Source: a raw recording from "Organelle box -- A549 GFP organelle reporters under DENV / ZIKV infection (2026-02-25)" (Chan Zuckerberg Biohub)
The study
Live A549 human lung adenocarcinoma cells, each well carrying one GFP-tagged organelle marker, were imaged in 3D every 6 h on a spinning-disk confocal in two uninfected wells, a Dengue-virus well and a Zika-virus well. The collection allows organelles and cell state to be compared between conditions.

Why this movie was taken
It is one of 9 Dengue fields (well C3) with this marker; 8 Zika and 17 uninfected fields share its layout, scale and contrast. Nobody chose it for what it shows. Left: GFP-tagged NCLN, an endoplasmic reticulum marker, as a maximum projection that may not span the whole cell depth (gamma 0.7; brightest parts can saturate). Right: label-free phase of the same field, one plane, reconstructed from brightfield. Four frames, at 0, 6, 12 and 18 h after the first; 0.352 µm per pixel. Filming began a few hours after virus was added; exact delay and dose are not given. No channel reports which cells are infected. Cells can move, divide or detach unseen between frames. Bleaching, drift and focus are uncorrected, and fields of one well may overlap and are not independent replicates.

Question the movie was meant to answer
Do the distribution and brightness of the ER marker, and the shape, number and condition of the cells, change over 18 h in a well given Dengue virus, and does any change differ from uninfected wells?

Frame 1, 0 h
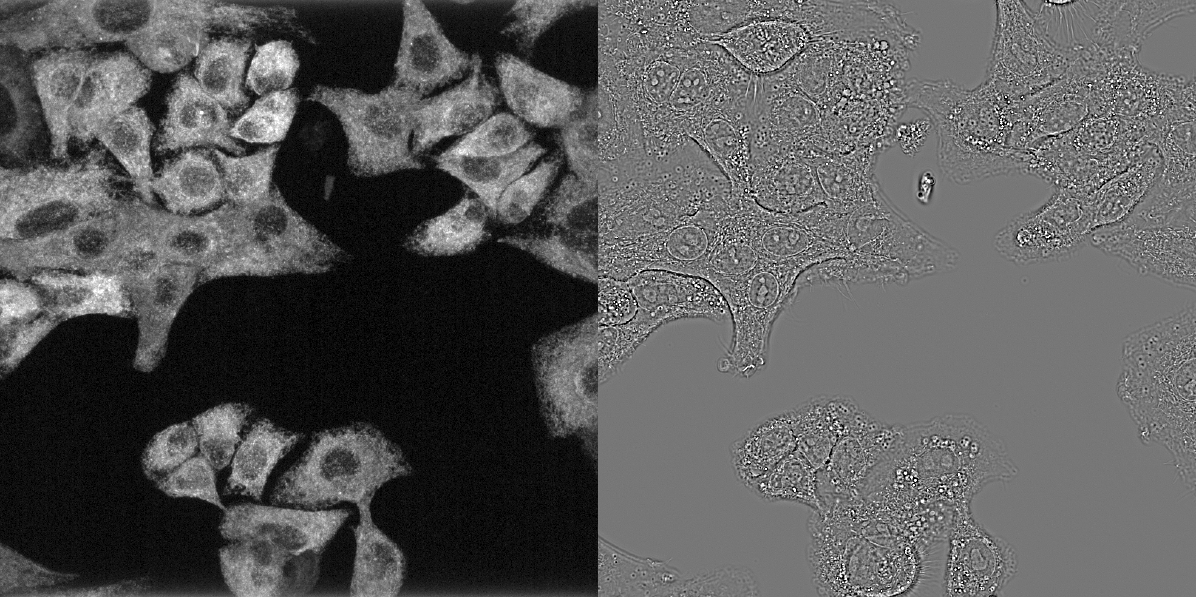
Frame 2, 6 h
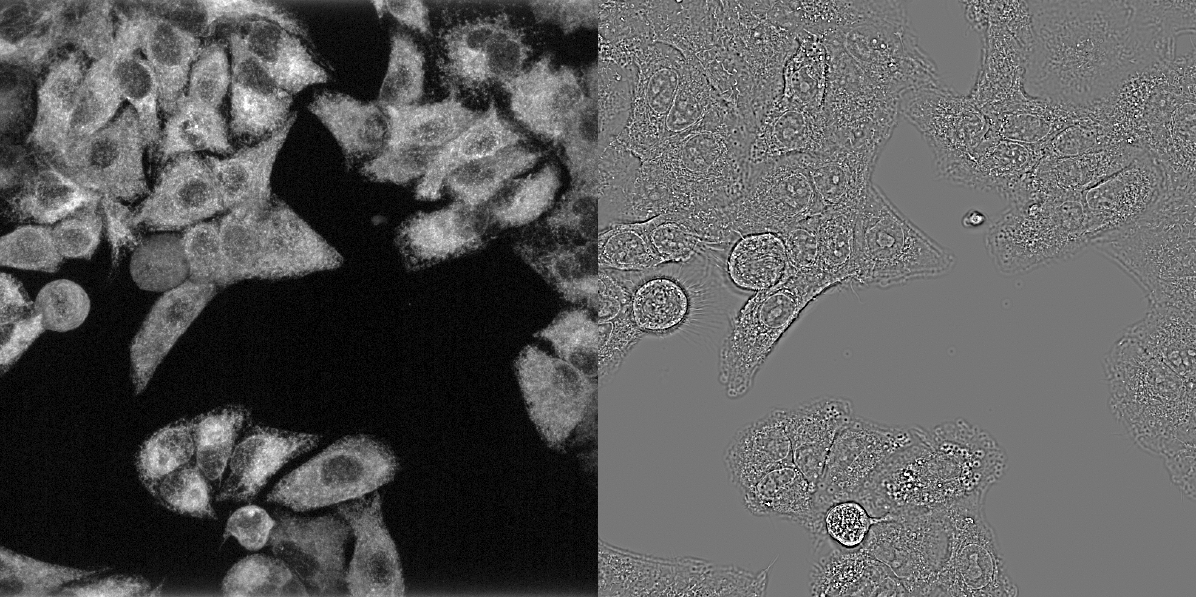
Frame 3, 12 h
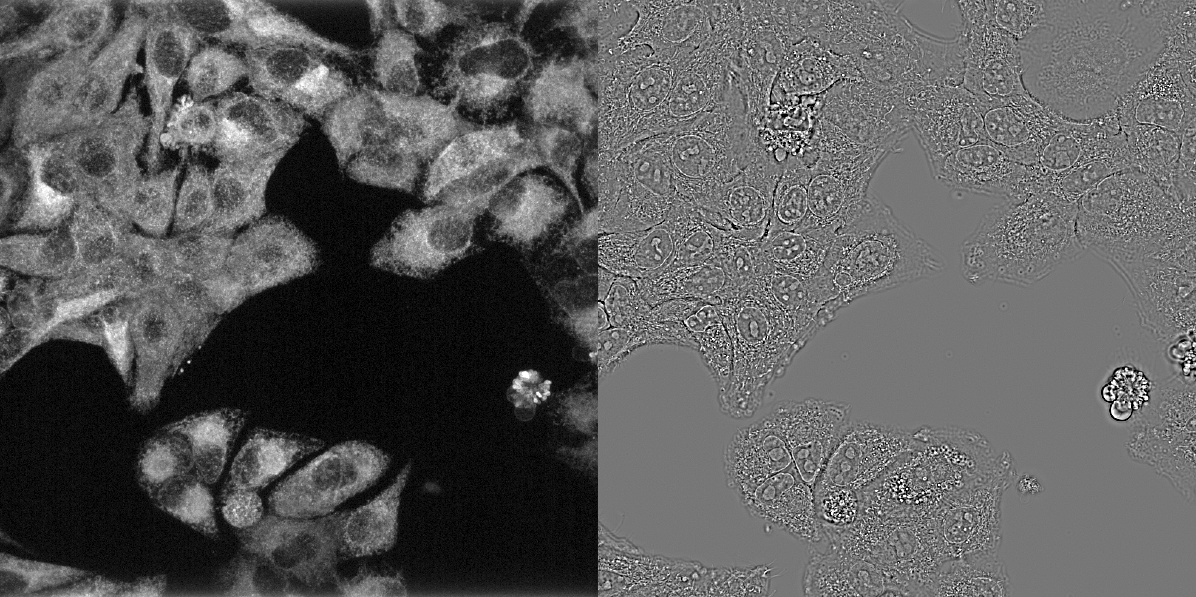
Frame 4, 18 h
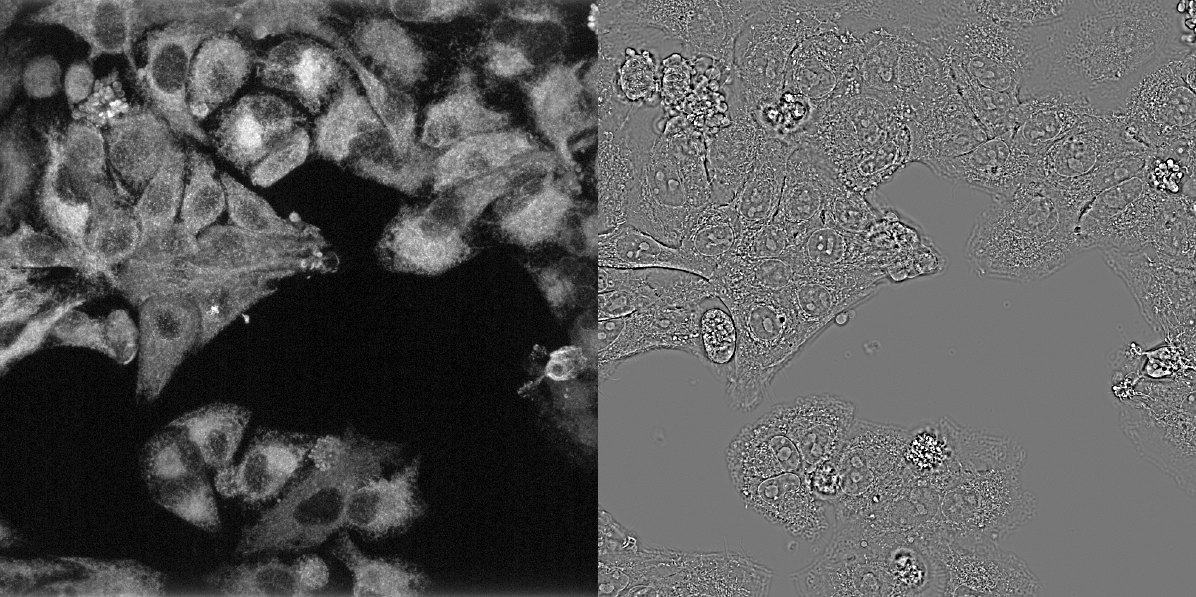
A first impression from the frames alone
ER gathering and cell death may fall on different cells. Seen: cells with dense juxtanuclear NCLN in the lower cluster (from 6 h) and in the upper island (from 12 h) appear to stay attached with an intact mesh to 18 h. The upper-island bleb cluster at 18 h lies where cells at 12 h had mostly ordinary, even NCLN. Inference: if the dense ER is viral remodelling, the infected cells may be surviving while other cells die, for example as bystanders responding to secreted factors. Alternatively, dying cells may pass through ER gathering too quickly for 6 h sampling. Known: flaviviruses can delay death in infected cells, and bystander death has been described for Dengue. This separates two changes that a field average would merge.

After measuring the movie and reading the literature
Gathered ER not shown to predict cell survival
In one Dengue-well field, all seven cells with the clearest clump of endoplasmic reticulum beside the nucleus stayed attached for the next 6 hours while four of 29 other cells were lost, but that split would arise by chance about 40% of the time, other fields do not repeat it, and no signal shows which cells were infected.

The decisive tests cannot be run: there is no infection signal, no death reporter and nothing between the 6 h frames. The tests that could be run mostly do not support the claim.

A549 cells with the ER protein NCLN-GFP were followed for 18 h in a Dengue well. The first reader saw that cells with dense ER beside the nucleus were not those that blebbed. In the pixels this is partly so. Four lower cells with dense ER at 6 h are attached at 18 h, as are three upper patch cells seen at 12 h. Four cells lost between 12 and 18 h had even or patch-less ER, and a 6 h cell lost by 12 h lay beside a surviving patch cell.

The counts are weak. From 12 to 18 h, 7 of 7 patch cells and 25 of 29 others survive, a split expected by chance 40% of the time. An index that scores the visible patches 2.5-4.0 gives the four losses 1.20-1.72 against survivors' median 1.85 (field-normalised p=0.025). From 6 to 12 h there is no difference (p=0.68), and pooled p is 0.05-0.07 with cells counted twice; the earlier index gave 0.11, 0.69 and 0.09. One patch-like cell becomes an oval body of unclear fate, and a crescent-bearing round cell dies.

Other fields do not repeat it. In DENV_3, two of three lost cells scored above the survivors' median; in ZIKV_5, two lost cells matched survivors and one probably carried a patch; DENV_5 was untraceable. Both uninfected fields reach the same or higher index with no traced loss, so the feature is not specific to infection by this measure.

Projection could contribute. A maximum projection that may miss part of the cell's depth makes thick, compact cells look brighter beside the nucleus and flat cells look even, and it overlays a dying cell on its neighbour; phase shows one plane, so a corpse may have drifted over a cell that did not die. Six-hour excerpting hides brief ER gathering. Drift and focus were not measured.

I favour small numbers, shape and sampling (about 65%). Infected survivors with dying bystanders is untested inference (about 8%). The nearest opened work, PMC9640912 and PMC10754076, already shows perinuclear ER gathering in infected live cells; PMC4823927 shows dengue protecting cells. In nine searches of open papers I found none linking ER gathering to the later death of the same cell. That link remains a hypothesis about one field, and the record reports nothing on it.

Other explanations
1. Dense ER is viral remodelling and infected cells outlive uninfected bystanders: about 8%. For: perinuclear ER gathering is documented in infected cells (PMC10754076, PMC9640912) and dengue can protect its host cell (PMC4823927). Against: uninfected wells show the same index; other fields do not agree; infection is not reported.
2. Dying cells also gather ER, but pass through it unseen between frames: about 17%. For: the crescent-bearing round cell dead at 12 h; DENV_3 losses at 2.83 and 2.43; the likely ZIKV_5 counter-example. Against: lower-cluster patches persist at least 12 h, so the state is not always brief.
3. Patch cells are simply thicker, compact and well attached (projection of shape): about 8% as the sole cause. For: patches lie in compact cells and occur in controls. Against: some are sharply bounded and brighten from 6 to 12 h (60,180).
4. Display or saturation artefact: about 2%; saturated pixels <0.03%. Projection is treated in the full report.

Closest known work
Nearest: PMC9640912 (opened, passages): FlavER live reporter; perinuclear ER intensity rises in DENV-infected single cells (n=14) and not in mock (n=12). Same: live single-cell ER gathering with Dengue. Differs: infection is reported; my search terms found no analysis of death by ER state.
PMC10754076 (opened, passages): live imaging shows ZIKV and DENV concentrate ER in perinuclear clusters; >80% of ZIKV-infected cells at 32 hpi. Differs: infection confirmed by NS proteins and dsRNA; no passage on cell fate found.
PMC4823927 (opened, passages): dengue-2 via PERK and autophagy protects MDCK and MEF cells from camptothecin; bulk, added toxin, no ER shape.
PMC5618009 (opened, passages): table lists DENV/JEV as pro-survival in N18, A549, BHK. PMC8024479 (opened, passages): viruses, flaviviruses included, can prevent or delay apoptosis. Neither relates single-cell ER shape to death in the passages read.
PMC5156923 (abstract only): HCV kills infected and bystander hepatoma cells.
What would be left as new is only the link from ER gathering to the later fate of the same cell, and that link is not established here.

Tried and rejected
A whole-field patch detector did not separate conditions: bright rounded cells and edges dominated. The seeded watershed index cut some patches from their nuclei (290,62 scored 1.41 despite a plain patch) and was replaced by the 35 px radial index, which recovered all 7 visible patch cells; its result was weaker and is reported. The radial index can include a neighbour's ER. DENV_5 tracking was abandoned as ambiguous. Tests needed but not possible: infection per cell, caspase or membrane integrity, frames between 6 h points. Not done: blinded fate scoring, tracking of 0-6 h fates, drift and focus measurement.

